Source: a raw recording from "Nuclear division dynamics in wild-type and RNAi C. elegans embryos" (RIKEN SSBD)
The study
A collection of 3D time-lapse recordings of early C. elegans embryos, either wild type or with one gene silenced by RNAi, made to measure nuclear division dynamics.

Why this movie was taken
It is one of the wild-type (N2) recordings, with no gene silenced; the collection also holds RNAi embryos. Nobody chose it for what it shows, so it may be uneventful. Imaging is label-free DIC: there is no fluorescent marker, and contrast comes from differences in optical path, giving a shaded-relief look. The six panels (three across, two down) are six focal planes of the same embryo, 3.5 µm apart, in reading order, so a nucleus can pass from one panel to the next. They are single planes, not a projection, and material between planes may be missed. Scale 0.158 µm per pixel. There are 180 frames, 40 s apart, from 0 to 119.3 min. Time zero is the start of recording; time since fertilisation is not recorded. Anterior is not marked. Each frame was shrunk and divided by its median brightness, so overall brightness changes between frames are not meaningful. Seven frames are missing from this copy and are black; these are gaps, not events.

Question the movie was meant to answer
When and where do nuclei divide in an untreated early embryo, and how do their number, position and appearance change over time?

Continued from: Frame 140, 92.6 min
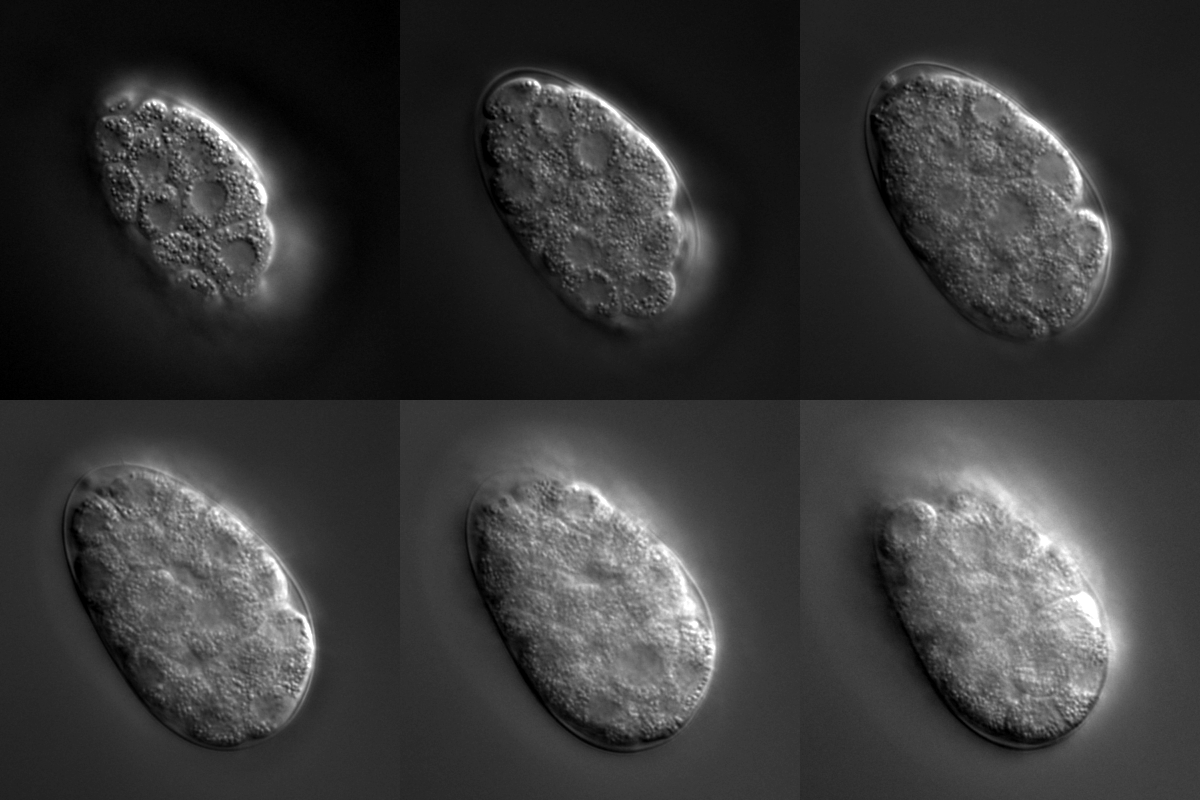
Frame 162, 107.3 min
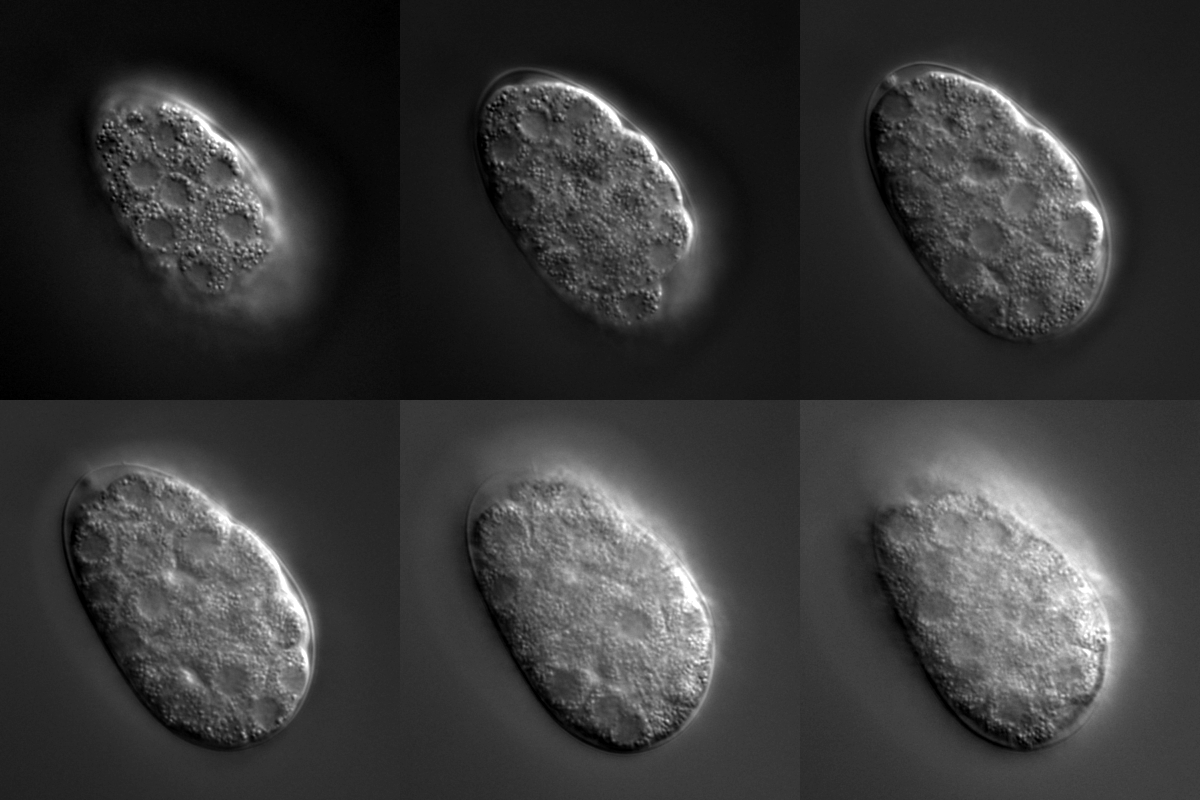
The internalised E daughters divide and the MS descendants follow, while the AB descendants that can be followed spend this interval in interphase. Ea's nucleus is lost by about 95 min and Ep's by about 97 min, roughly 41 minutes after E divided. Round nuclei then re-form well inside the embryo, and four are present by about 104 to 106 min, spread over the third to fifth planes, so Ea and Ep have probably each divided into two. This matches the 40 to 42 minute cycle known for these cells, against 22 to 24 minutes for the MS daughters (PMC4152275).

On the shallow ventral flank the four MS nuclei fade at about 99 min, and furrows separate rounded cells at 99.3 to 101.3 min. More and smaller round nuclei lie in the shallow planes by 107.3 min and the outline is smoother. This is about 25 minutes after the previous MS round, so the MS cycle is lengthening too. The count is probably about 50.

The deep anterior lobe from the last AB round flattens against its neighbours by about 97 min and keeps a distinct nucleus to 107.3 min, about 15 minutes after that round. The ventral cleft largely closes, and cells with their own nuclei now lie between the shell and the four interior nuclei, so the E cells are probably fully covered.

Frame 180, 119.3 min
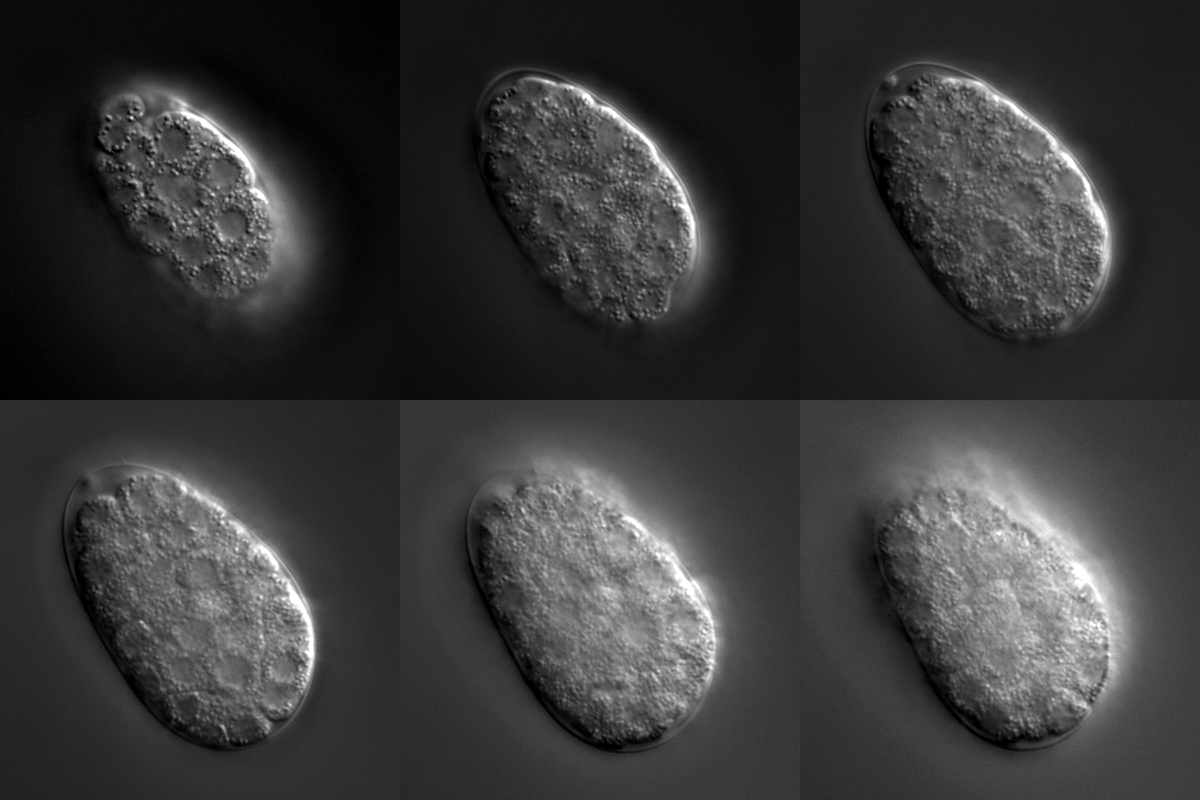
The AB descendants appear to enter another division round, taking the embryo from about 50 cells toward an estimated 80, though completion is not established. In the deep anterior cells, large smooth nuclei and sharp boundaries at 109.3 to 111.3 min soften by 113.3 min. New clefts and lobes appear by 115.3 min, followed by smaller, less distinct profiles, probably after envelope breakdown and cytokinesis. Roughly 26 minutes after the previous AB round, this extends the slowing of a cycle that began near 15 minutes.

A notch in the adjoining deep flank opens around 115 min and largely disappears by 119.3 min, as cells probably round up and then re-adhere. The shallow cells are not all in step. Two lose their round nuclei at about 117 to 118 min, and a small lobe lies at the anterior end. Three others keep round nuclei to the end; these may be MS descendants, which divided less than 20 minutes earlier.

The four interior nuclei, presumed E granddaughters, do not divide: at least three stay distinct and well inside the embryo to 119.3 min, while the fourth, deepest one is softer. The ventral surface outside them stays closed and flattens, so their internalisation appears lasting. Presumed P4 can no longer be told apart from its neighbours.

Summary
The embryo divides a fixed cytoplasm into ever smaller cells, each lineage keeping its own cycle time. P0's pronuclei met and lost their outlines by about 2.7 min, and furrowing from 4.7 min began producing larger AB and smaller P1. AB divided before P1 (19 to 21 min), giving the four-cell diamond. ABa and ABp divided through the embryo's depth at about 33 min, followed by EMS (about 36 to 39 min) and P2 (about 41 min). Known PAR polarity and P2-to-EMS signalling can explain these unequal, oriented divisions, but no molecules were imaged.

AB-derived cells then divided in near-synchronous rounds around 46 to 49, 63 to 66 and 85 to 92 min, with another probably starting near 113 min. MS, E and C divided between these rounds, from about 54 to 60 min, and P3 probably divided at about 65 min. MS descendants divided again near 75 and 100 min. Mitotic cells rounded and opened clefts; interphase cells flattened and rebuilt smooth nuclei. Ea and Ep moved inward, by about 7 and 4.5 µm between 78 and 94 min, were covered by neighbours and probably divided inside at about 95 to 98 min. This fits gastrulation.

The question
The movie answers partly: clearly to about eight cells, well for the MS and E lineages after that, less securely for the rest. Nuclei divided at the times above, first along the long axis in P0, then in different directions in each lineage. The frames at 0.0, 32.0 and 41.3 min show the pronuclei, mitotic ABa and ABp beside interphase EMS and P2, and P2's unequal daughters. By 69.3 min, smaller nuclei spread through several planes, and by about 105 min four lie in the interior. Estimated counts rise to about 12 (52.7 min), 24 (69.3 min), 26 (80.6 min), 44 (92.6 min) and 50 (107.3 min). The final round's completion and total are uncertain at 119.3 min. Six planes miss some nuclei, DIC does not resolve chromosomes here, and late identities are inferred from position and timing.

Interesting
1. Cycles lengthen at different rates: AB from about 15 to 17, 23 and 26 minutes, MS from about 17 to 21 and 25, and the E daughters to about 41. A changing nuclear-to-cytoplasmic ratio or dilution of maternal regulators could slow AB as its nuclei shrink, but the E delay is known to need WEE-1.1 (PMC4152275). I am confident of the trend, less of the last AB interval. Histone-labelled lineages in embryos of altered size or ploidy would test this.

2. AB cells skew at 32.7 to 33.3 min, and between 38.7 and 46 min MS and ABal shift about two planes toward the presumed right while P3 sinks the other way; the polar body stays put. Chiral cortical flow explains the first skew in other work (PMC7394549). The second happens between AB divisions, so MS motility or spreading of ABpr may drive it. Both movements are secure; their causes are not. Labelled myosin and membranes, imaged with and without compression or after reducing RhoA signalling, would separate them.

3. The anterior gap, about 6 µm wide at 0.0 min, closes by about 21 min, reopens to about 8 µm at 32.0 min as ABa enters mitosis, and largely closes again by 36.7 min at mid-depth. Reversal argues against simple swelling. Mitotic cortical tension pulling cells round, then relaxation in interphase, would explain it. Imaging cortical myosin with segmented cell volumes would test this.

